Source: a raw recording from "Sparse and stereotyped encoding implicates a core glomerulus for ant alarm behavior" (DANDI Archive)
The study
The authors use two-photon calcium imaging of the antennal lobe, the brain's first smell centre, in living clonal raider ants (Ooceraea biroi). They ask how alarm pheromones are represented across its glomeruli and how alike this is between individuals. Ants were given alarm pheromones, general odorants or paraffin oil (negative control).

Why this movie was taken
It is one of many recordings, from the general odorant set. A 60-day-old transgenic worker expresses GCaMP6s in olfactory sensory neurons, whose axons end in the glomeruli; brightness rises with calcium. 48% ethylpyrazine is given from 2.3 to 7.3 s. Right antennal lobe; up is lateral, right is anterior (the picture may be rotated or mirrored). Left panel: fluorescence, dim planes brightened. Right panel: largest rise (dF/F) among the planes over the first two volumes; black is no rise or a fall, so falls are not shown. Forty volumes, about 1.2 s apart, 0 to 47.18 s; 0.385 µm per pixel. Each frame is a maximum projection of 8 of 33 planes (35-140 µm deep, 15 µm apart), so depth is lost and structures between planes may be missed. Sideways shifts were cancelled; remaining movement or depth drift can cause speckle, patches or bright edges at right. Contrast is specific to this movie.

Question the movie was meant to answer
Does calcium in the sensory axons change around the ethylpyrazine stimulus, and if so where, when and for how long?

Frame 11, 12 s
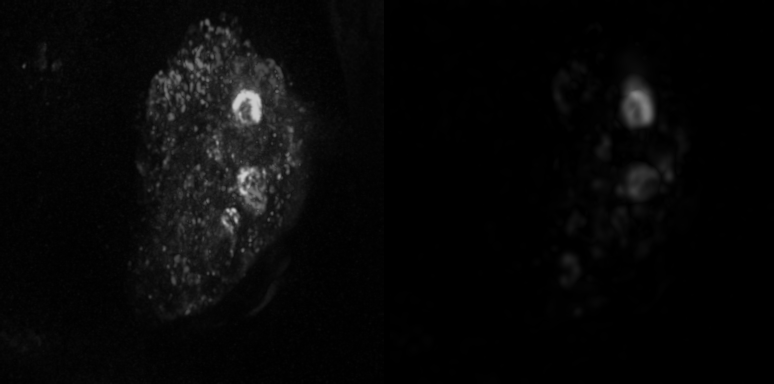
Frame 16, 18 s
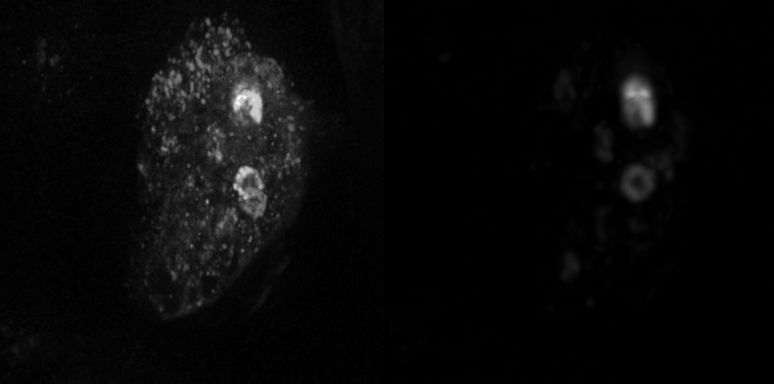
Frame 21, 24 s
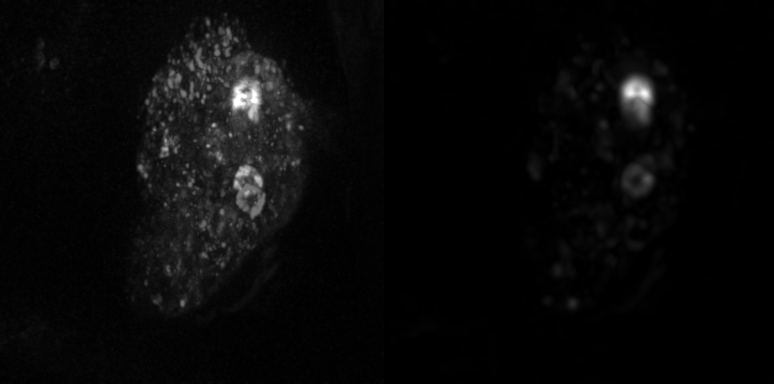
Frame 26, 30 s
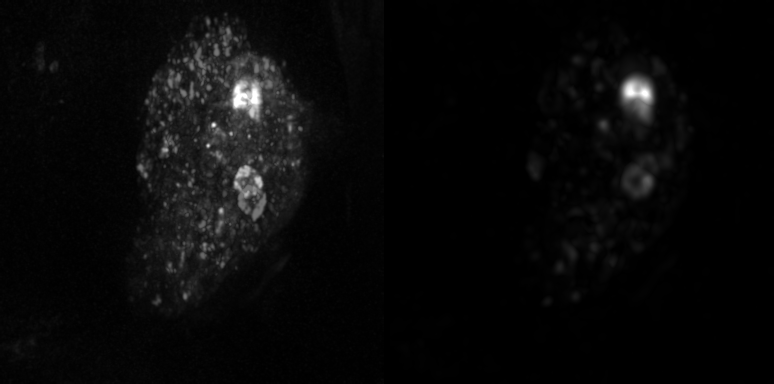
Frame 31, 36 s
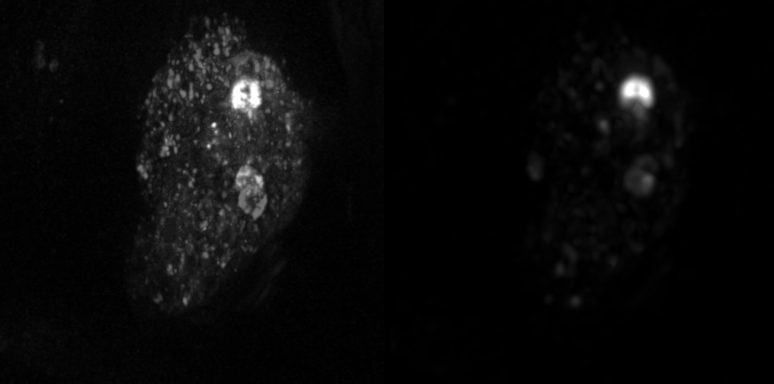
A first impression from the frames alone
Sensory-axon calcium stays high for at least 40 s after a 5 s ethylpyrazine pulse. Frames: both glomeruli are still clearly above baseline at 47 s, although delivery ended at 7.3 s. Known: GCaMP6s normally decays within seconds, so indicator decay alone is an unlikely cause. Inference: the receptor neurons keep firing, odour lingers at the antenna, or these terminals clear calcium slowly. A primary input this long would blur stimulus offset and could act as a short sensory memory or keep arousal high.

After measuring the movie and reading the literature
Ant smell signal outlasts a five-second odour puff
After a five-second puff of ethylpyrazine, the strongest signal in the ants' smell-sensing nerve endings stayed near or above its early level to the end of the 47-second film in 4 of 4 recordings from three ants, but the cause is untested and odour clinging to the tubing or antenna could explain it.

The tests that would settle the cause, odour measured at the antenna, sensillum spikes, nerve stimulation and a paraffin-oil trial, could not be run. What follows is what is seen, then what is guessed.

Olfactory sensory axons were imaged while ethylpyrazine was given for five seconds. In the main movie the upper glomerulus goes from 353% at 12 s to 547% at 46 s, the lower from 184 to 122%. Both end far above random discs (95th percentile 40%), so the first reader's observation holds. But the lower has lost about half, and more in undivided fluorescence (0.42 of its early rise). The climb of the upper is not safe: the lobe moves in depth, and a texture jump at frame 35 coincides with a fall from 404 to 306%. The panel takes the largest change among planes with different gain, which can inflate such steps.

The same site rule was applied to every movie. The strongest ethylpyrazine site keeps at least 0.88 of its early level in 4 of 4 movies, 3 ants. In the two steadier ants, frames matched for depth give 1.01 and 0.95 and undivided fluorescence 1.10 and 0.84, so projection or drift did not make the persistence. Among strong ethylpyrazine sites 6 of 9 persist like this and 3 of 9 drop to 0.55-0.56; weaker sites are mixed. With 3-hexanone in the same ant, 7 of 7 strong sites fall to 0.15-0.38; with alarm pheromone in another ant, 3 of 3 clear sites fall to 0.12-0.23. Each contrast is one movie.

At a matching position and similar early size, the upper site falls after 3-hexanone but not after ethylpyrazine. Indicator decay is therefore a poor explanation, and the odour dependence suggests, without showing, a continuing drive at the receptor. Against a clean contrast, the lower glomerulus overlaps with 3-hexanone in undivided fluorescence, and the upper is slow after 3-hexanone too (half-fall at 41 s), so local clearance may contribute. Rising after valve closure is no help: pheromone sites do it too.

Lingering odour and a slowly released ligand cannot be separated. The sister study's methods describe air streams and valves, with no odour measurement at the antenna in what I read. The nearest opened paper shows fly olfactory neurons firing for minutes after half-second pulses and names pyrazines as similar. Fly sensory axons also show prolonged calcium, without odour identity after the pulse, which weakens the memory idea. The source paper could not be opened. What remains new is an ant case with ethylpyrazine, conditional on excluding lingering odour.

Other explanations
1) Slow calcium clearance or indicator saturation in particular terminals, about 20%. FOR: the upper site is among the slowest after 3-hexanone (half-fall at 41 s, other strong sites mostly 17-29 s); very large responses; likely clipping. AGAINST: it still falls to 0.38 after 3-hexanone at equal early dF/F; smaller responses in two other ants persist (127-269% in rec_15991044, 174% in rec_15991572).
2) Depth drift, projection or display: under 5% for persistence, about 70% as main cause of the late growth in ant 5. FOR: steps coincide with texture jumps; largest-of-planes dF/F with per-plane gain can inflate. AGAINST for persistence: depth-matched ratios 1.01 and 0.95 and undivided fluorescence 1.10 and 0.84 in two ants.
3) Antennal-lobe feedback onto sensory terminals, about 5%: untested.
4) Damage or lasting overload, under 3%: both trials of ant 5 start with the upper glomerulus dark, so whichever came second shows recovery; interval unknown.
Sensory memory or arousal: untested, no behaviour or downstream cells.

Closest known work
Nearest opened: PMC4735300. Drosophila Or42b neurons fire for minutes after a 0.5 s pulse of some ligands (methyl 2-propenoate, several minutes; methyl propionate, about 220 s), other activators end in 2-6 s; it likens this to a class of pyrazine ligands for Or33a and Or59b, citing Montague et al. 2011. Same: ligand-dependent sensory response far outlasting the pulse. Differs: fly, spikes. Left as new: an ant, axonal calcium, ethylpyrazine, 3 ants, and only if lingering odour is excluded.
Montague et al. 2011 ('Similar odorants elicit different behavioral and physiological responses, some supersustained'): not available, known from that citation.
PMC5960692 (opened): Drosophila ORN axon calcium; median 27% of responses 'prolonged', most positive ones at baseline within the 20 s recording, stimulus checked by PID. Post-odour ORN patterns carried no odour identity, against the memory reading.
PMC2841603 (opened): Camponotus fellah projection neurons; return over several seconds, some prolonged tonic components after 1 s odour.
PMC11265976 (opened): same preparation; slower 3-hexanone decline with age.

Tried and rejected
Persistence as pure depth artefact: rejected by depth-matched late frames and undivided fluorescence in two other ants; matching was only fair in the main movie and failed in rec_16004343. Growth of the upper glomerulus as a calcium rise: not accepted. Rise after valve closure as a sign of lingering ethylpyrazine: withdrawn, since pheromone sites rise too. 'Both glomeruli persist equally': rejected, the lower loses about half. Frames 27-28 of rec_16004343 matched to frame 7 (2.6-2.9): discarded, frame 7 is still rising. GCaMP6s decay as cause: rejected by faster falls with 3-hexanone and pheromone. The pheromone contrast alone is weak (12%, small responses, other ant and age; the fluorescence rise there is too small for a ratio). Weak ethylpyrazine sites in the main movie fell to half by 15.7-31.5 s, but at 46-84% peak they are within or near the noise of random discs.

